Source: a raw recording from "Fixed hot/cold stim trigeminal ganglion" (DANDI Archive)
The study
Larval zebrafish with a nuclear calcium indicator in neurons are imaged by two-photon microscopy while flowing water is warmed and cooled in a fixed sequence, to study responses to hot and cold.

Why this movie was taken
It is one of several planes (index 2) from fish 49, 5 days post fertilisation, nac -/-; Elavl3-H2B:GCaMP6s, each with its own run of the sequence. The plane was aimed at the trigeminal ganglion (head somatosensory neurons); neighbouring brain and ganglia may be included. Nuclei brighten as calcium rises. The file name says 'vglut', possibly an unlisted second label. Single panel, 0.434 µm per pixel, 0-1073 s in 198 frames, each averaging 5.4 s, so brief events are blurred. Fixed contrast, slight smoothing, no motion or bleaching correction; sideways or depth shifts can mimic activity. Approximate water temperature: 25 °C at 0 s, 19 at 78 s, 25 at 117 s, 24 at 137 s, 31 at 174 s, 29 at 196 s, 34 at 227 s, 32 at 256-318 s, cooling to 19 by 417 s, 18 at 498 s, 25 at 544-628 s, 32 at 662-737 s, 26 at 809 s, 25 at 867 s, 19 at 920 s, 18 at 972 s, 29 at 1010-1024 s, 26 at 1053 s, 31 at 1073 s.

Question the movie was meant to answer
Does fluorescence of any nuclei change with warming or cooling, and if so where and when?

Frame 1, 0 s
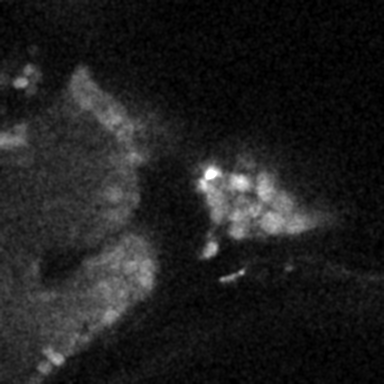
The trigeminal ganglion sits beside the brain as a wedge of tightly packed sensory neurons, tapering away from it, with one or two nuclei set slightly apart near its brain-facing side. These neurons normally send one branch to free endings in the head skin and another into the hindbrain, so they bring temperature, touch and irritant signals into the brain. In other larval zebrafish work, some trigeminal neurons respond to heating, partly through TRP channels such as Trpv1, and others change with cooling. When a neuron fires, calcium enters the soma and reaches the nucleus, where H2B:GCaMP6s reports it with a lag and a slow decay of seconds.

The experiment will ask which neurons follow warming, cooling or the rate of change, and whether brain neurons at the neighbouring margin follow them.

Now, at about 25 °C before the first cooling, the ganglion neurons already differ: one small nucleus at the brain-facing corner is saturated, a few are moderately bright and most are dimmer, while the brain nuclei are fainter still. A single frame cannot separate ongoing calcium from unequal indicator expression or focal depth, so this is a baseline. The saturated nucleus could also hide further rises.

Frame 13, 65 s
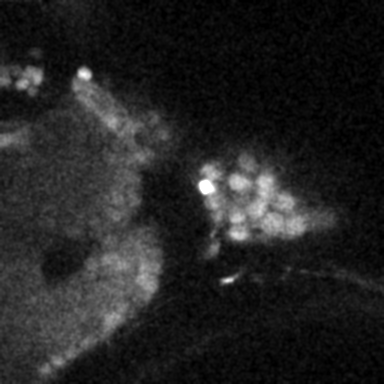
One neuron at the ganglion's brain-facing corner probably quiets as the water cools towards 19 °C. Its nucleus is saturated through 44 s, then drops by 54 s to about the level of ordinary ganglion nuclei, while its neighbours hold their brightness and position. A fall within about 10 s fits calcium being cleared after firing slows, plus GCaMP6s decay, though saturation could hide an earlier start. So its starting brightness was largely calcium rather than expression. Cooling may have removed a warm drive, but the end of a spontaneous burst would look the same; later cycles can separate these.

The adjacent neuron is already saturated by 11 s and stays so, which could mean sustained activity or strong expression. Its apparent rise is ambiguous because the plane shifted in depth before 11 s: a nucleus appeared at the brain margin as the detached one below the ganglion faded. The settled plane from 11 s is therefore a better baseline than 0 s. Most other ganglion and brain neurons show no clear response to this cooling.

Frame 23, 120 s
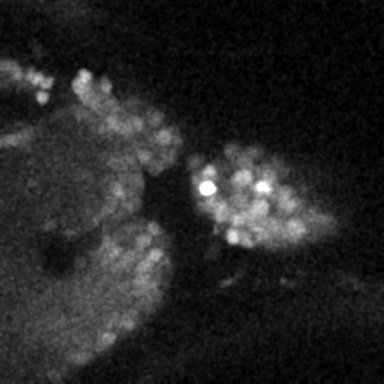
The tissue's depth relative to the imaging plane shifts as the water cools and rewarms, so many changes here cannot be read as neural activity. Around the cold point, the saturated corner neuron shrinks and dims through 93 s while the detached cell below the ganglion sharpens. During rewarming to 25 °C this reverses and overshoots: the corner nucleus is full again by 103 s, and by 120 s the detached cell and the nearby fibre have faded as different nuclei appear along the brain margin. Thermal expansion or fish movement probably causes this.

One neuron in the ganglion's upper middle is a candidate warming response: it brightens at 109 s and saturates by 120 s, far more than its neighbours. Calcium entry during rewarming could do this, but so could a bright nucleus entering focus.

The other corner neuron, which dropped at 49-54 s, does not return to saturation. The plane just after its fall closely matched the plane before it, so its quieting looks real. Because 25 °C does not restore it, the end of a spontaneous or initial burst is likelier than the loss of a steady warm drive.

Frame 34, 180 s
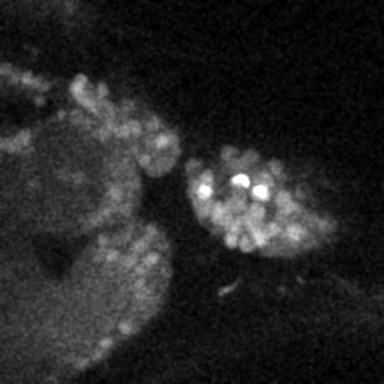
A neuron in the ganglion's upper middle probably fires as the water warms from about 24 to 30 °C, the clearest candidate warming response so far. Its nucleus is ordinary through 158 s, is saturated by 163 s and stays so at 180 s. Depth alone explains this poorly, because the nucleus was already visible at 120-131 s, in a plane much like that at 169 s, yet far dimmer. Its crescent shape may mean two touching nuclei. Heat-gated channels such as Trpv1 could drive the calcium entry, but this movie cannot show which.

The earlier warming candidate beside it fades by 153 s, then saturates again at 163-169 s. Repeating with warming supports a response, but depth shifted in parallel: the detached cell faintly returned at 153-158 s, then vanished.

The corner nucleus shrinks and dims slightly by 180 s, probably partly leaving focus, though reduced firing is possible. Most other ganglion neurons change only modestly, so any strong response is confined to a few cells, and the brain shows no clear response.

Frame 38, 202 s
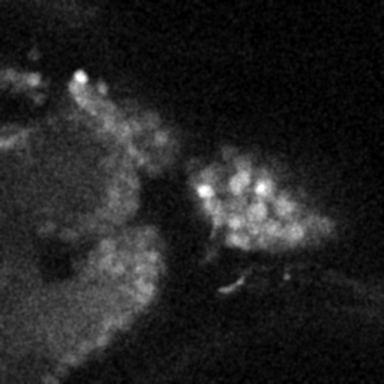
The two warming candidates in the ganglion's upper middle lose brightness as the water eases from about 31 to 29 °C. Both nuclei stay saturated through 191 s and dim by 196 s. By 202 s the first is close to ordinary ganglion brightness, while its neighbour keeps only a small bright core. Less firing, followed by calcium clearance and GCaMP6s decay, would fit heat-driven neurons whose drive has weakened or adapted.

The tissue shifts in depth at the same time, however, so this does not settle the matter. The ganglion's upper nuclei fade, the fibre below lengthens, and a thin process and faint patch emerge beneath the brain-facing edge, probably the detached cell returning. The corner neuron is bright again, which supports focus loss rather than heat-induced quieting at 180 s.

One nucleus at the far end of the upper brain margin brightens at 196 s and saturates by 202 s. It may be firing, but could equally be entering focus. The coming rise to 34 °C will test whether the candidates recover.

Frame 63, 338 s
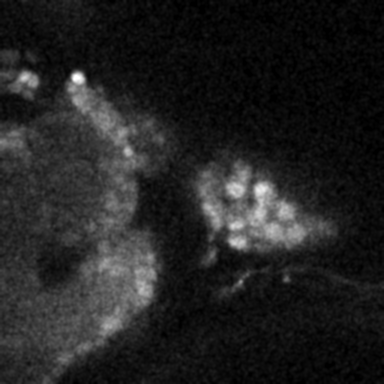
The crescent-shaped neuron in the ganglion's upper middle probably fires again as the water reaches 34 °C. Its nucleus is ordinary at 212 s, saturated at 218-251 s and ordinary by 267 s, although the water is still about 32 °C. The fall on the plateau suggests it follows the temperature rise, adapts, or needs more than 32 °C. Its neighbour also saturates at 218 s, then fades slowly, which strengthens it as a second warming candidate.

The corner neuron quiets gradually. Saturated for most of the first 200 s, in cold and warmth alike, its nucleus dims from 202 s and is below its neighbours by about 310 s. By 240 s it is clearly dimmer than at 185 s in a closely matched plane, so this is probably falling calcium, and it does not track temperature.

At 316 s, a neuron at the lower, brain-facing edge and one toward the tapered end flash together for one frame while the water is still near 32 °C. Shared input, such as touch or movement, fits better than heat. A lower-margin brain neuron fires separately, bright by 305 s and fading by 327 s.

The far upper-margin nucleus stays bright through warmth and early cooling, so it probably does not track temperature. The detached cell returns by 272 s at 32 °C, so tissue depth does not simply follow water temperature either.

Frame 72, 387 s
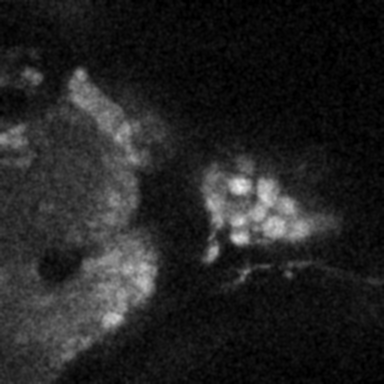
No ganglion neuron gives a clear cooling response as the water cools steadily towards 19 °C. Most nuclei keep ordinary brightness, and none switches abruptly to saturation as the crescent-shaped warming candidate did. One nucleus in the ganglion's upper middle, on its brain-facing side, brightens modestly by 370 s and stays so. Cooling-driven calcium entry is possible, but that cell was already among the brightest.

Slow tissue movement is the likelier cause of most changes. The detached cell and the process joining it to the ganglion sharpen gradually from 338 to 387 s, while paired nuclei along the lower brain margin lose definition and another farther down brightens. Warm-driven neurons that had already quieted would show little further fall, so cold inhibition cannot be excluded.

The far upper-margin nucleus holds its brightness to 359 s, then dims to near its neighbours by 381 s. Earlier I judged it independent of temperature; this fall reopens that question, though focus loss is as likely as reduced firing.

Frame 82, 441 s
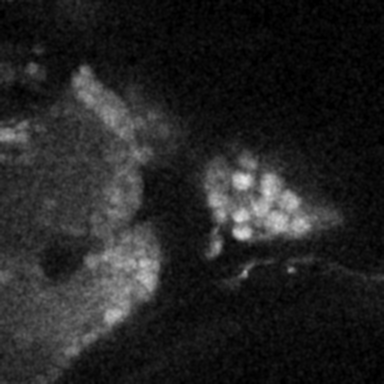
One neuron at the ganglion's lower, brain-facing edge fires briefly as the water nears 19 °C, the only distinct event in the cold. Its nucleus brightens at 403 s, is close to saturation at 409 s and is back near its starting level by 419-425 s, while its immediate neighbours and the detached cell hold steady. A short rise and fall in a nearly unchanged plane fits calcium entry followed by clearance. It could be a response to the last part of the cooling. However, what looks like the same neuron flashed at 316 s, at about 32 °C, so it may simply be a cell that bursts now and then.

The crescent-shaped warming candidate shows no abrupt rise, so cold does not visibly activate it. Its low calcium fits a neuron driven by warming, although it had already quieted before cooling, so inhibition by cold could go unseen. The bright neuron in the upper middle, on the brain-facing side, stays bright with little further rise; sustained firing remains possible, but strong indicator expression or good focus would also look this way.

The steady plane makes other large cold-evoked calcium rises in these nuclei unlikely, but it says nothing about neurons outside the plane. Brain neurons show no distinct response.

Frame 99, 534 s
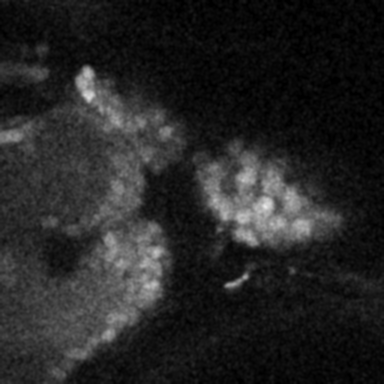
The ganglion neurons keep largely steady calcium while the water stays near 18-19 °C: through 517 s the same nuclei hold similar brightness, so no in-plane neuron shows a clear response to prolonged cold.

Rewarming towards 25 °C then changes the picture by 534 s, but mostly through tissue movement. The detached cell nearly vanishes, the fibre below the ganglion shortens to a bright fragment, and different nuclei appear along the brain margin, all at once. The first rewarming brought a similar shift, so thermal expansion or a temperature-evoked movement is plausible.

One neuron near the ganglion's centre stands out at 534 s and could be responding to warming, while the bright upper-middle neuron dims, as a cold-driven cell might. Both changes coincide with the shift, so neither is convincing. At the far upper brain margin, the tip nucleus is brighter by 501 s, still in the cold, and neighbours join it at 534 s; firing and refocusing are both possible. The 25 °C hold will show whether these changes persist in a settled plane.

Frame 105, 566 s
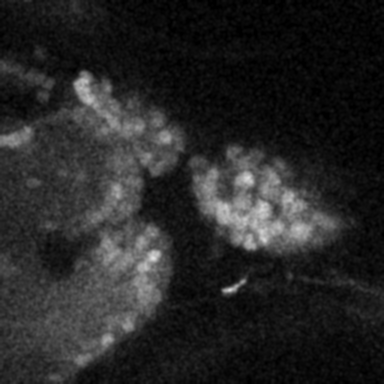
The ganglion neurons settle back to ordinary calcium levels as the water levels off at 25 °C, and none reaches saturation. The central neuron that stood out at 534 s fades over about 10-15 s and is close to its neighbours by 550 s. A brief burst during rewarming, followed by adaptation and GCaMP6s decay, would look like this. However, the tissue was still shifting as it faded: nuclei at the ganglion's upper edge sharpened while the last trace of the detached cell disappeared, so focus loss is at least as likely.

The upper-middle neuron is bright again by about 545 s and stays so at 25 °C, which weakens its earlier dimming as evidence of a cold-driven cell that had quieted.

From about 550 s the plane is steadier. One neuron in the lower brain margin stands out more by 561-566 s, possibly firing, but with no temperature change to follow. The far upper-margin tip dims somewhat, so its earlier brightening did not fully persist.

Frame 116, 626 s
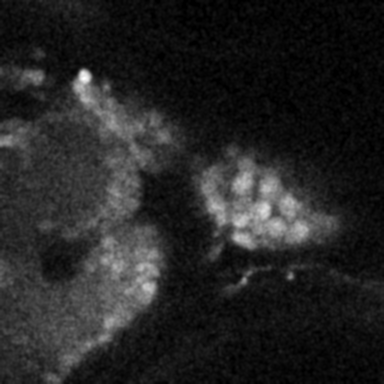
The ganglion neurons show no clear calcium response while the water holds at about 25 °C. The tissue sinks or rises slowly through the plane instead, mainly between 577 and 599 s. The detached cell and its process faintly return below the brain-facing edge, the fibre lengthens, and fewer, larger-looking nuclei stand out in the ganglion. The upper-middle neuron elongates without becoming clearly brighter, as expected of a nucleus cut at another depth. With temperature steady, this may be delayed mechanical relaxation after rewarming, or the fish settling.

The lower-margin brain neuron that stood out at 566 s fades by 599 s as others farther down appear, so its suggested firing now looks more like focus.

The far upper-margin tip nucleus brightens by 599 s and is near saturation at 626 s. Spontaneous firing is possible, but its rise began during the shift; no temperature change explains it.

The plane is steadier from 599 s, giving a better baseline for the coming warming to 32 °C.

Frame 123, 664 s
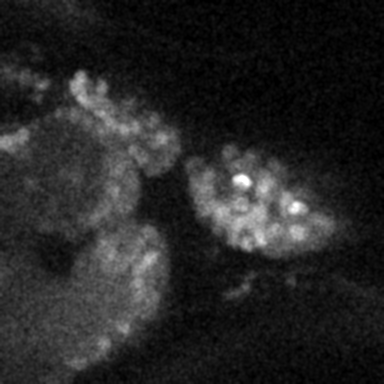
One neuron in the ganglion's upper middle probably fires as the water warms from 25 to 32 °C, making this a third warming step with a strong rise in this part of the ganglion. Its nucleus is ordinary at 643 s, stands out by 654 s and saturates at 659-664 s. Its position and crescent shape suggest the earlier warming candidate, though slices at different depths make that identity uncertain. The rise begins while the detached cell and long fibre are still visible, before most of the depth shift, which favours calcium entry over refocusing. Saturation near 32 °C shows that, if this is the same cell, it does not need more than 32 °C.

A second neuron toward the tapered end saturates only at 664 s, as the detached cell vanishes and the fibre shortens, so a heat response is less secure there. Other ganglion and brain neurons show no clear response.

The far upper-margin tip dims by 659 s despite warming; with its earlier brightness in heat, this argues against simple temperature tracking, though focus loss could contribute.

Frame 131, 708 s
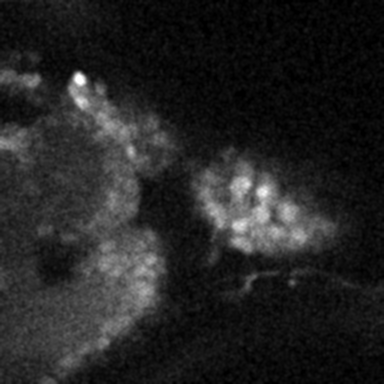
Two ganglion neurons quiet while the water stays at about 32 °C, but only the crescent-shaped one is a good heat candidate. It declines slowly: dimmer by 681-686 s, before the plane moves much, and only moderately bright by 708 s, as if its firing adapts over some 40 s.

The neuron toward the tapered end is bright only at 664-670 s and ordinary by 675 s, while surrounding nuclei stay nearly unchanged. That fits a short burst and calcium clearance. What looks like the same cell flashed at 316 s on the earlier warm plateau, and it brightens again for one frame at 692 s, both times together with the neuron at the lower, brain-facing edge. Shared input, such as touch or movement, or spontaneous firing explains these bursts better than heating alone.

From about 692 s the tissue shifts again: the process beneath the brain-facing edge faintly returns, the fibre lengthens and the ganglion's upper nuclei fade. The neuron beside the crescent-shaped one is brighter at 708 s than in similar planes at 25 °C, so warm-driven activity probably contributes, though it comes late on the plateau.

The far upper-margin tip climbs from 686 s to saturation by 697-703 s. It also brightened at steady 25 °C when the detached cell returned, so focus probably contributes.

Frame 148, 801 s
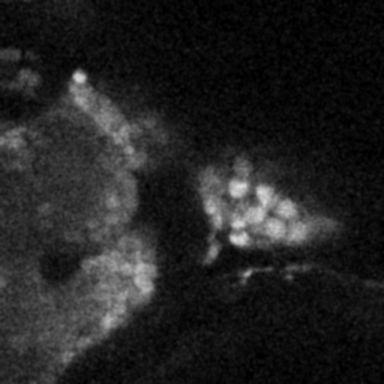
The ganglion neurons show no abrupt cooling response as the water falls from about 32 °C after 737 s towards 26 °C. One upper-middle neuron, beside the crescent-shaped candidate, is brightest near 763 s, stays bright to about 790 s and is close to ordinary by 801 s. At 784 s it is still brighter than in similar planes at 26-29 °C during the previous cooling. It may therefore be warm-driven and quieting slowly, although the plane shifts as it fades. The bright nucleus on its brain-facing side stays fairly bright, as strong expression would.

One neuron at the ganglion's lower, brain-facing edge stands out more from 752 s and remains bright at 801 s. It reached the same level when a similar plane returned during the previous cooling, and it brightens gradually as the detached cell does, so refocusing explains it better than a response to cold.

From 768 to 801 s the detached cell and its process sharpen, the fibre below fragments, and a different set of nuclei stands out along the lower brain margin. The previous cooling also sharpened this cell slowly, so tissue movement probably accompanies cooling, though not exclusively.

The far upper-margin tip nucleus stays saturated to about 768 s, then dims, again during cooling. Its brightness at 25 °C earlier and this depth shift prevent a firm thermal reading.

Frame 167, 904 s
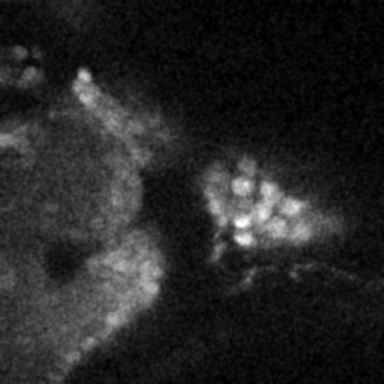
The inner neuron at the ganglion's lower, brain-facing edge fires as the water cools from 25 °C to about 21 °C. Its nucleus is fairly steady through 899 s, then near saturation at 904 s. Its outer neighbour and the neuron toward the tapered end brighten much less at the same time. Most surrounding nuclei change little and the detached cell stays in view, favouring calcium entry over refocusing, although the fibre fades slightly.

The inner neuron's burst at 409 s also came during cooling near 20 °C, so a cooling response is possible. But it flashed at 316 and 692 s too, at about 32 °C and both times with the tapered-end neuron, so cooling cannot be its only trigger. Touch, movement or spontaneous firing remain alternatives. If cold does drive it, zebrafish lack Trpm8 (PMC4614861), so another mechanism, perhaps closure of potassium channels, would be needed.

One brain neuron at the margin facing the ganglion is saturated at 833 s but indistinct at 817 and 850 s, while its surroundings barely change. A short, probably spontaneous burst fits, since the water is nearly steady. The crescent-shaped warming candidate shows no abrupt rise.

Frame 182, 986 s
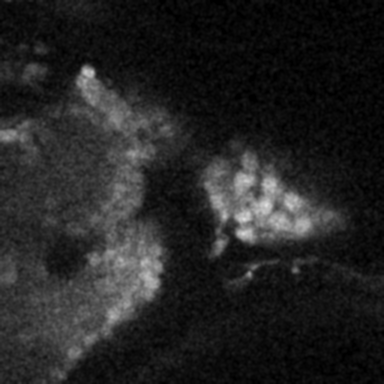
The inner neuron at the ganglion's lower, brain-facing edge finishes a brief burst as the water reaches 19 °C. Its nucleus is saturated at 910-915 s and ordinary by 926-931 s, although the water stays cold. The neuron toward the tapered end brightens with it at 910 s and is fading by 920-926 s. The detached cell, the fibre and most nuclei around them change much less, so firing followed by calcium clearance and GCaMP6s decay fits better than focus loss.

This is the longest burst of the inner cell so far, and the one at 409 s also came as the water neared 19-20 °C, so falling temperature may raise its firing. Its single-frame flashes at 316 and 692 s, at about 32 °C and also with the tapered-end neuron, argue against a dedicated cold sensor. A pair of neurons sharing an input, such as touch or self-movement, or firing irregularly, would fit all four events.

The outer neighbour stays bright through the cold and fades only slightly by 986 s. It has been bright whenever a similar plane returned, so strong expression and good focus remain the likelier reading.

Other ganglion and brain neurons show no clear response, including the warming candidates as rewarming begins by 986 s.

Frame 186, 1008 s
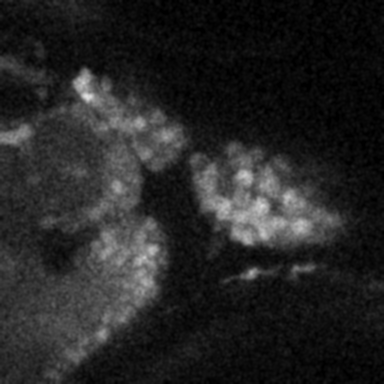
The warming candidates do not clearly fire as the water climbs from about 18 to 29 °C. A compact nucleus in the ganglion's upper middle, near the crescent-shaped neuron's usual place, stands out more by 1002-1008 s, but it neither saturates nor appears abruptly. Earlier strong rises came as the water neared 30-34 °C, so the heat-driven neuron may need more than about 29 °C rather than any fast warming, though indicator lag or a missed slice could also hide a response.

Depth shift again explains most of the change: the detached cell fades steadily from 991 s, the fibre shortens to bright fragments by 1008 s, and a rounded cluster of brain nuclei emerges opposite the ganglion's upper edge. This third such shift on rewarming from cold supports thermal movement.

The two cold candidates at the lower, brain-facing edge become less distinct, the inner one by 997 s. Their dimming is no evidence of warm-induced quieting, nor is the second bright nucleus at the far upper-margin tip evidence of firing.

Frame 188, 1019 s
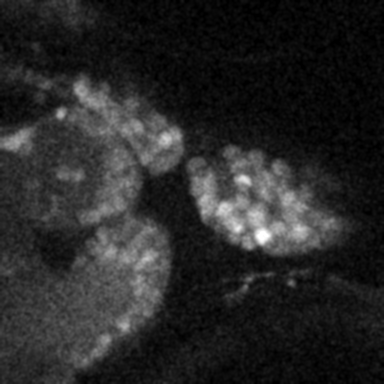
One neuron at the ganglion's lower edge probably fires as the water reaches about 29 °C and holds there. Its nucleus is ordinary at 1008 s, bright at 1013 s and saturated at 1019 s, while adjacent nuclei change far less. Calcium entering during the fast warming and reaching the nucleus with a lag would fit. A bright nucleus moving into focus remains possible, because the fibre below fades and shows a new side branch, the detached cell's last process disappears, and a small nucleus appears near the far upper brain margin.

The upper-middle nucleus also brightens by 1013 s and takes on a narrow, crescent-like profile at 1019 s, as the warming candidate did earlier. If it is the same cell, it can respond near 29 °C, so my suggestion at 1008 s that it may need more heat now looks doubtful; its response was probably just delayed. Its narrowing could partly reflect the new depth.

No brain neurons show a distinct response.

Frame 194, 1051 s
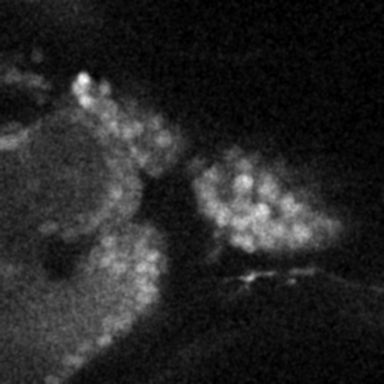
The two warming candidates in the ganglion probably stay active while the water is near 29 °C, then quiet as it eases towards 26 °C. The lower-edge neuron stays bright through 1035 s apart from a small dip at 1024 s, is dimmer by 1040 s and is close to ordinary brightness by 1046 s. The upper-middle neuron peaks around 1029 s, remains bright through 1040 s and is only moderately bright by 1051 s. Weaker heat drive or adaptation, followed by calcium clearance and GCaMP6s decay, would fit.

Most of the ganglion holds its depth until about 1040 s, which supports sustained calcium. The later falls are less secure: by 1046-1051 s the process beneath the brain-facing edge returns, the upper nuclei blur and the far upper-margin tip brightens to saturation. That tip has brightened during similar returns before, so focus is a likely cause.

The upper-middle nucleus also becomes round, so its crescent profile is a weaker identity marker than I assumed. A lower-margin brain neuron brightens modestly at 1035-1046 s; firing is possible but unproven.

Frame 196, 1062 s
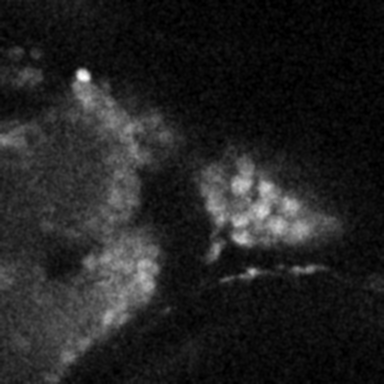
The ganglion neurons show no clear new warming response by 1062 s, although the water has turned from about 26 °C back up to roughly 28 °C. The upper-middle candidate is only moderately bright and looks broader, perhaps two nuclei. This fits a drive still below the 29-34 °C reached in earlier responses, or nuclear calcium lagging the turn. The lower-edge candidate can no longer be judged, because its nucleus is no longer distinct at this depth.

The tissue meanwhile keeps moving through the plane. The detached cell and its process sharpen steadily, the ganglion's upper and brain-facing nuclei fade, the fibre loses its side branch, and brain nuclei change along both margins. Because this continues into rewarming, it is probably a delayed mechanical effect of the preceding cooling, or fish movement, so tissue depth does not follow water temperature instantly.

At the far upper margin, the tip nucleus remains near saturation, but the one beside it, bright at 1057 s, is lost by 1062 s as nearby nuclei blur. Focus loss is likelier than quieting there.

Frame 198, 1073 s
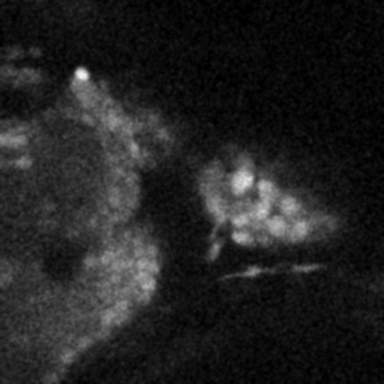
One neuron in the ganglion's upper middle probably begins to fire again as the water warms from about 28 to 31 °C. Its nucleus brightens in two steps, at 1068 and 1073 s, and ends as the brightest in the ganglion, though not fully saturated, while most surrounding nuclei hold steady or fade slightly. It is also brighter than in the most similar planes at 27-28 °C before the previous warm plateau. The rise fits the earlier responses near 29-34 °C in this region, with calcium entry during heating reaching the nucleus after a lag. The lower-edge candidate lies outside this plane, so its absence says nothing about its response.

Refocusing could contribute: the detached cell and its process stay visible, but the lower-margin brain nuclei blur, the fibre loses its small fragments, and a nucleus deeper in the brain appears at 1073 s. The far upper-margin tip changes little.

Recording ends with this rise unfinished, so its peak and any adaptation go unseen. Repeated warming best supports this upper-middle group; changing depth leaves single-cell identity uncertain.

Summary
Trigeminal neurons carry temperature signals from head skin to the hindbrain; H2B:GCaMP6s reports their firing with a lag, as calcium reaches the nucleus. Most ganglion neurons changed little across the thermal cycles. A small upper-middle group probably fired during warming. Its crescent-shaped nucleus saturated at 163-191 s (about 30-31 °C) and 218-251 s (about 33-34 °C), but was ordinary by 267 s, although the water was still near 32 °C. Strong rises returned at 654-686 s and 1013-1046 s, and another was under way at 1073 s. Its neighbour saturated at 114-142, 163-191 and 218 s and was bright again at 708-790 s. A lower-edge neuron brightened at 1013-1040 s.

Other activity did not follow temperature. Two corner neurons began saturated; one quieted at about 50 s, the other between 202 and 310 s, and neither recovered. A neuron at the lower, brain-facing edge flashed at 316, 409, 692 and 904-920 s, and one toward the tapered end at 316, 664-670, 692 and 904-915 s. Single brain neurons burst at 305-321 s and 833 s. The tissue repeatedly moved through the imaging plane, leaving cell identity uncertain between cycles.

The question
Partly. A few ganglion nuclei probably brighten with warming, mainly in the upper middle, as water nears 29-34 °C. At 163-180, 245, 659-670 and 1040 s the crescent-shaped nucleus is far brighter than in the most similar planes at 25 °C, so depth alone does not explain it. In the next plane of the same fish, recorded in its own run, nuclei in the same place also brightened near 31 and 34 °C and at 665 s.

No cooling-specific neuron is established. The inner lower-edge cell fired twice as water neared 19-20 °C, but also twice at about 32 °C. No convincing response accompanied the first cooling, and neighbouring brain neurons showed no repeatable thermal response. Saturation, single-plane sampling and depth shifts prevent a firm count of responders, thresholds or cold-inhibited cells.

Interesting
1. Warm-responsive neurons may adapt: the crescent-shaped nucleus fell within about 15 s around 256-267 s, and over about 40 s on the second plateau, while the water stayed near 32 °C. It may signal rising temperature more than level. Confidence is moderate; volumetric imaging with steps and slow ramps to the same temperatures would test this.

2. Two separated neurons, at the lower edge and toward the tapered end, flashed together three times, in warm and cold water. They may share a touch or self-movement input, with cooling perhaps prolonging the last burst. Confidence is moderate for the pairing, low for the cause. Recording tail movement, and repeating in paralysed fish, would test it.

3. Tissue position followed the rate of temperature change about 30 s late, here and in three other planes of this fish (correlation near 0.9); another fish showed a different pattern. This explains why the detached cell faded after warming, sharpened after cooling and returned at steady temperatures. Thermal expansion of mount or optics is likely, but altered muscle tone is not excluded. Confidence is high for movement, moderate for a mechanical cause. Fixed beads in the mount, and paralysed fish, would separate these.

